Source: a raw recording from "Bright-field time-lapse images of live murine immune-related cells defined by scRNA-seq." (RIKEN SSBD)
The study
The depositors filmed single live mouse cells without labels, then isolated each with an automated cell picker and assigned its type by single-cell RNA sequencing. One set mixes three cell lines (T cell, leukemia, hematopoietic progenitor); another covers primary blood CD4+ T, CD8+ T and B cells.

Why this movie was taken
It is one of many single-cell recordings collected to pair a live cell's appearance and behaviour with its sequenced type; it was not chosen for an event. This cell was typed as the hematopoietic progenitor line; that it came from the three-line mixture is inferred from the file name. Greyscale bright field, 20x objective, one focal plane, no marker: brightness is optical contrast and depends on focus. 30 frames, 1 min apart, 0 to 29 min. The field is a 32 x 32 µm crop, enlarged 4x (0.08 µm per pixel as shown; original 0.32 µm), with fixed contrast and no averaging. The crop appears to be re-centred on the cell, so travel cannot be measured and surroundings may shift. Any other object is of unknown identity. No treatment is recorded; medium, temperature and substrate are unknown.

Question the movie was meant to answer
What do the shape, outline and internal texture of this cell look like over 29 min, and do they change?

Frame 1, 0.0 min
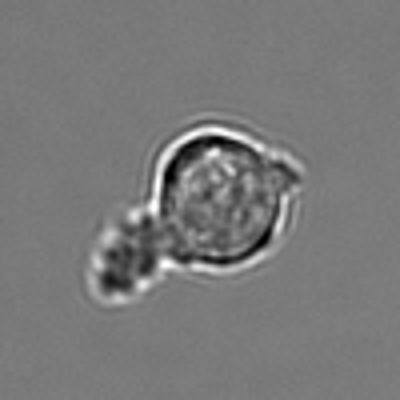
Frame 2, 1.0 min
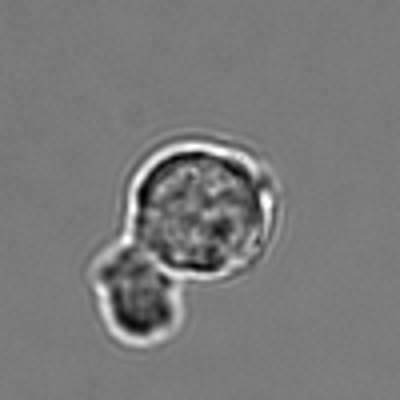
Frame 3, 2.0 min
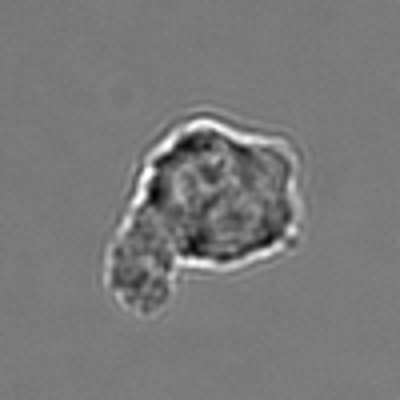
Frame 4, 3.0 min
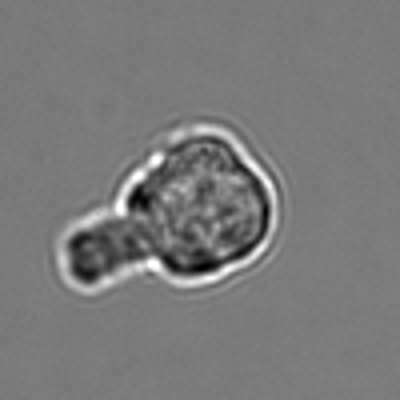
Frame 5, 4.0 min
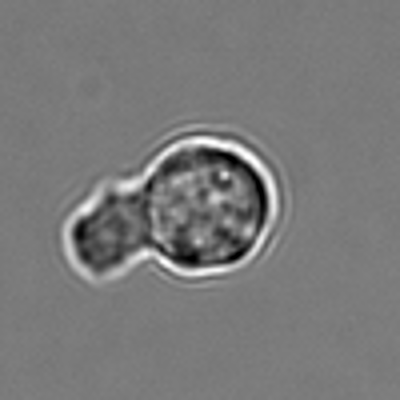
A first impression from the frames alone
A large lobe is taken fully into the body and not regrown. Seen: a lobe about 5-6 µm wide persists for 7 min while its outline changes. From 8 min it widens to match the body, passes through a two-ended form, and by 14 min only one nearly circular cell remains. No comparable lobe returns. Most other deformations last a minute or two, so this one is on a different time scale. Inference: a uropod-like rear or long-lived protrusion lost its constricted neck, and pressure then equalised between the two compartments. A neck that opens before the lobe shrinks suggests loss of local constriction rather than steady pulling-in of the tip.

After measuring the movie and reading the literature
Large side lobe vanishes into rounding progenitor cell
In one of four filmed blood-progenitor cells, a large side lobe present from the first frame widened after about seven minutes, became indistinguishable from the body within about three more, and did not return in the 15 minutes after the cell had become round.

What cannot be tested comes first. One focal plane with no marker cannot show that the lobe is a uropod, that its neck lost contractile tension, or that pressure equalised; and the one size test of merging went against it.

The sequence itself is real, in 1 of 4 progenitor cells. The cell enters the movie with a side lobe covering about a fifth to a quarter of its area. It persists from 0 to 7 min, widens, is no longer separable by about 10 min, and the outline is nearly circular at 14 min, with no comparable lobe afterwards. Frame repeats do not explain it.

The crop follows the cell, but its motion can be partly undone. The faint background registers between frames, and a dust spot then stays within about 0.4 µm over frames 2-16. The cell's centroid moves about 6 µm between 1 and 8 min. The lobe lies on the rear half in 8 of 9 steps, though mostly to the rear and side. The tip keeps its x position until 7 min, then comes in as the opposite edge stalls. This is consistent with a recovered leukocyte rear. It is not a fixed tail: the lobe swings about 80 degrees and its tip moves several µm in y. Drift is possible too, since the round cell later shifts 11.9 µm in a minute.

The neck is 4-6 µm until 7 min and gone at 8 min, while most shortening comes between 9 and 12 min. The order agrees with the first reader, but the tip has already moved in 2 µm at 8 min, so steady pulling-in is not excluded. The lobe-side share of area rises from about 0.24 to 0.6, as if contents entered the lobe, but two chords were placed by hand and one automatic chord disagrees.

Against merging, body diameter does not grow (12.4 to 11.4-12.1 µm), and area and rough volume fall. With an overlap-like arc at 9 min, this keeps a lobe turned out of focus alive at about 18%. Widening to near-equal halves and the lasting absence favour reabsorption, about 70%.

Of five other movies, none repeats it: three progenitors and one T-line cell have no such lobe; a leukemia cell has large lobes that change every 1-3 min, plus a smaller knob visible in many frames.

No source paper was found. The nearest opened paper, PMC7010256, describes polarised and round states in leukemic cells and cites them for progenitors. Left as new is one filmed neck-and-lobe sequence, ordinary in kind. Fast 3D imaging with membrane and myosin markers would decide.

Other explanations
1. Lobe turns out of the focal plane, about 18%. For: internal arc in frame 10, halo change at frame 14, no body growth, area loss close to the lobe's area. Against: lobe widens to match the body first, two near-equal halves in frames 11-12, no return in frames 16-30 despite deformation and displacement. Only 3D imaging settles it.
2. Separate neighbour or apoptotic body fused or engulfed, about 4%. Against: connected outline, similar texture, no inclusion afterwards (by eye).
3. Regressing unequal division, about 3%. Against: lobe only about a fifth to a quarter of area; no nuclear marker.
4. Dying cell or ordinary bleb, about 5%. Against: lobe lasts at least 7 min and the cell still deforms to 29 min.
Within reabsorption, the mechanism is open: (a) tip pulled in; (b) neck relaxes and the compartments merge; (c) a constriction moves over the body and contents pass into the lobe. For (c): lobe-side share 0.24 to about 0.6. Against (c): shallow notches, almost none in frame 9, two chords by hand, one automatic chord in disagreement. The data do not choose between (a) and (b).
Crop movement, frame repeats: do not explain the shape change.

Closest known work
Nearest opened: PMC7010256 (passages): CLL cells polarise spontaneously with leading edge and uropod, polarised cells move faster than round ones, and it states the same polarity for human blood stem and progenitor cells. Same: polarised and round states. Differs: human CLL, no account of how a lobe is lost. What is left as new: one filmed sequence of neck and lobe widening before rounding in a mouse progenitor line.
PMC2794375 (opened, passages): progenitors switch from spherical to polarised; flotillins in the uropod. Differs: formation and markers, not loss.
PMC2808253 (opened, passages): nocodazole-treated T cells make transient uropod-like protrusions that retract. Differs: drug, T line.
PMC3808352 (opened, passages): RhoA/myosin contraction retracts the neutrophil tail. Differs: pulling-in, mutant.
PMC4649139 (opened, passages): transplanted progenitors elongated when motile, rounded when they stop. Differs: days, no lobe fate.
PMC10935795 (opened, passages): about 95% of mouse HSC/MPP cells spherical in DIC, rest irregular; static.
PMC3305346 (opened, passages): curvature waves travel rearward at about 36 µm/min in non-adherent Dictyostelium, absent without myosin II. Differs: much faster, other organism.
PMC6391022, PMC3212573: not opened, abstracts only.

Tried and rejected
Body growth as a test of merging: no growth, which counts against merging, though the mask includes halo and dents. Volume of revolution: fall of about 18% (frames 13-16) or 8% (frames 17-18), not decisive because it assumes circular cross-sections. Principal-axis tip positions after frame 11: axis arbitrary in a nearly round cell. Automatic chords in frames 8, 9, 13-16, and the curvature chord in frame 10: unrelated dents. Background registration in frames 17-20: weak or failed, not used beyond noting the 11.9 µm step (frames 16-17, peak ratio about 2). A trailing tail fixed to the dish: rejected, since the tip moves in y. The lobe detector is positive on the leukemia cell, so zeros elsewhere mean something.

